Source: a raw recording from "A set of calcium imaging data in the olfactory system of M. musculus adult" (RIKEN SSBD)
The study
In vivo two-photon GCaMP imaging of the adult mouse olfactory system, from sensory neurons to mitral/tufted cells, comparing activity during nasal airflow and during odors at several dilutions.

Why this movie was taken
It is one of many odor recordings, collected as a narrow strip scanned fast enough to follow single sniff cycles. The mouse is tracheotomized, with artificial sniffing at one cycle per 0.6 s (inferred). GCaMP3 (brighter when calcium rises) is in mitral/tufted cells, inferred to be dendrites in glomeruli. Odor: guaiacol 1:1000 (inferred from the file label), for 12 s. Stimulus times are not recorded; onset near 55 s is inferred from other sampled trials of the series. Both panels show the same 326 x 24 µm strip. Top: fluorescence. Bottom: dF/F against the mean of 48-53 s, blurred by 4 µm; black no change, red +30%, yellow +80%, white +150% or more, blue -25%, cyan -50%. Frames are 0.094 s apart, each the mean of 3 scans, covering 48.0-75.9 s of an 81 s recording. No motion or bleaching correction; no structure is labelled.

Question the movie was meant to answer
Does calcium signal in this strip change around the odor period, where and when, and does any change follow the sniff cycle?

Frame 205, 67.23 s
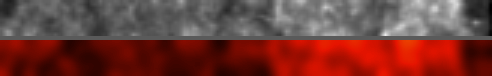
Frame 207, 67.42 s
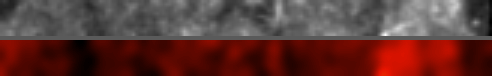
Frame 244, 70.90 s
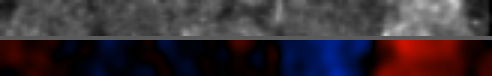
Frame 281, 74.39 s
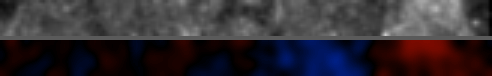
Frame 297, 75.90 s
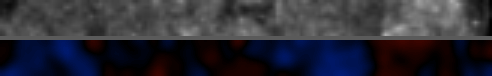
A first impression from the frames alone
The strongest guaiacol responder stays below its pre-odor level for at least 8 s and loses most of its airflow ripple. After the pulses stop, GCaMP3 signal sits about 5-9% below baseline to the end of the movie, and the sniff ripple falls from about 3% to about 1%, while the end glomeruli keep pulsing. The notes report the deficit in all four trials. Lower resting signal together with weaker airflow response suggests that the glomerulus loses resting drive and sensitivity together. Receptor adaptation shared by odor and pressure signals would do this; so would lasting presynaptic or periglomerular inhibition. Such a state would bias what the next sniffs report.

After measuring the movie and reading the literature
Strongest odor responder goes dim and quiet afterwards
In 4 of 4 trials in one mouse, the patch of smell-processing tissue that responded most to guaiacol stayed below its starting brightness for at least 8 seconds after the odor and pulsed about 70% less with each artificial sniff, while two other patches, about 65 and 185 µm away centre to centre, kept most of their pulsing.

The tests that would name a cause could not be run: there is no no-odor trial, receptor-axon recording, second pulse or reference dye. One test that could be run limits the claim: cycles that were dimmer before odor already had smaller ripple, and extending that relation to the post-odor level predicts a ripple as small as the measured one, or smaller, in 3 of 4 trials. The fit is weak and the extension long.

What is seen: mitral/tufted dendrites brighten slightly with each artificial sniff, about 1.66 times a second. In 4 of 4 trials, the strongest guaiacol responder falls below its pre-odor level after the pulses stop and stays 7-11% lower until the movie ends. Its ripple falls from 3.2-3.9% to 1.05-1.23%. Every post-odor window is below every pre-odor window in 4 of 4 trials, and the ripple above the neighbouring background nearly vanishes. The observation is confirmed for one glomerulus in one animal.

Ripple loss is not private to it. The left glomerulus loses 13-25%, the right 8-31%, and the middle strip 29-57%, with no mean deficit there in three trials. Among these regions, the sustained drop of the mean is special to the strongest responder, apart from a 3% drop in the middle strip in trial 1.

The simplest reading is one fall in activity, lowering mean and ripple together. Lost ripple and a half-second sensor decay predict a lost mean of the right order, but background-corrected ripple predicts too little. A spatial match between deficit and prior ripple does not survive an independent window in 2 of 4 trials. Separate losses of drive and sensitivity are therefore not shown, and sensor nonlinearity may supply much of the ripple loss.

Processing: averaging 3 scans barely affects a 1.66 Hz ripple and does so equally before and after. The 4 µm blur can mix neighbours, but both panels agree. The offset and colour scale change the size, not the sign. The excerpt ends at 75.9 s, so recovery is unseen, and pre-odor levels were steady. Bleaching and motion are unlikely.

Cause is open. Adaptation of glomeruli through the periphery is published; so is output suppression not seen in input. Lateral inhibition from the right glomerulus is unlikely, because its rebound fades while the deficit stays flat.

Nearest known is PMC8474650. What is left as new is the pairing of post-odor dimming with weaker airflow ripple, not found in passages read. The likely source paper could not be opened. The decisive test: receptor-axon imaging with pressure pulses after odor.

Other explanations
(a) Sensory neuron adaptation shared by odor and airflow signals. For: strongest responder affected most; odor response declines during exposure; peripheral habituation is published (PMC4585128). Against: left and middle also responded (16-29% dF/F in the three printed trials) with no comparable deficit; input more stable than output in PMC8474650. Untested. About 40%.
(b) Intraglomerular or presynaptic inhibition, or mitral/tufted after-suppression. For: suppression seen in some output but not input-like glomeruli (PMC8474650). Untested. About 40%.
(c) Lateral inhibition from the rebounding right glomerulus or the bright edge process at x about 279. Against: right decays at -3.4 to -4.2 %/s and the edge process is at or below baseline by 72-74 s, while the deficit stays flat. About 8%.
(d) Sensor nonlinearity: at lower calcium GCaMP under-reports ripple. It cannot create the mean deficit, but it could account for much of the ripple loss; the extrapolation in a check agrees in 3 of 4 trials. About 40% as a major contributor to the ripple loss.
(e) Hemodynamic dimming or acidification. Could lower F by several percent; would scale ripple only by the same fraction. Not excluded for part of the mean. About 8%.
(f) Bleaching, focus or motion: baseline returns by the next numbered trial, no shift, neighbours not dimmed. Under 3%.
(g) A general fall in sniff drive: left loses 13-25% in 4 of 4 trials, right 8-31%, so a small general loss is likely; it does not reach 70%.

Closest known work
Nearest: PMC8474650 (opened), Storace and Cohen 2021. Same: mitral/tufted glomeruli, adaptation, and a minority of output glomeruli with off-responses or suppression (2/500 off-increase then suppression, 9/500 suppressed) unlike input. Different: repeated 3 s odors; no airflow ripple in the passages read. Left as new: post-odor dimming and smaller airflow ripple together in the strongest responder of one field.
PMC4585128 (opened), Ogg et al. 2015: glomerular odor responses 70% of normal 1 min after a 30 s odor, recovered by 6 min, attributed to the periphery. Tests odor responses, not resting level or airflow ripple.
PMC8059884 (opened): suppressed mitral/tufted signals often accompany glutamate below baseline; not a post-odor airflow test.
PMC13116878 (opened): resting glomerular calcium is partly airflow-driven and drops with nostril plugging; no post-odor state in passages read.
PMC3578271 (opened): off and inhibited juxtaglomerular cells. PMC3027679 (opened): airflow alone patterns some mitral/tufted cells. PMC6597857 (opened): clean-air responses in 22/231 tufted cells. PMC8369031, PMC8275716 (opened): no match in passages read.

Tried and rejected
First colour calibration (blue -25% at B=200) made the deficit too deep; corrected to B=255. Fixed 1.667 Hz replaced by a fitted frequency. Recovery within the movie: none clear in the mean; ripple rises slightly in some trials (top panel 1.3 to 3.0% in trial 4). The pixel match between deficit and pre-odor ripple (r -0.71, -0.52, -0.80) was dropped as support: it fails with an independent window in 2 of 4 trials. The claim that dimming cannot explain the ripple loss was withdrawn after a check. Post-odor phase delays in left and right ripples (10-32 and 33-72 degrees) were not pursued. Offset-decay fits were too variable for a strict mean/ripple prediction.

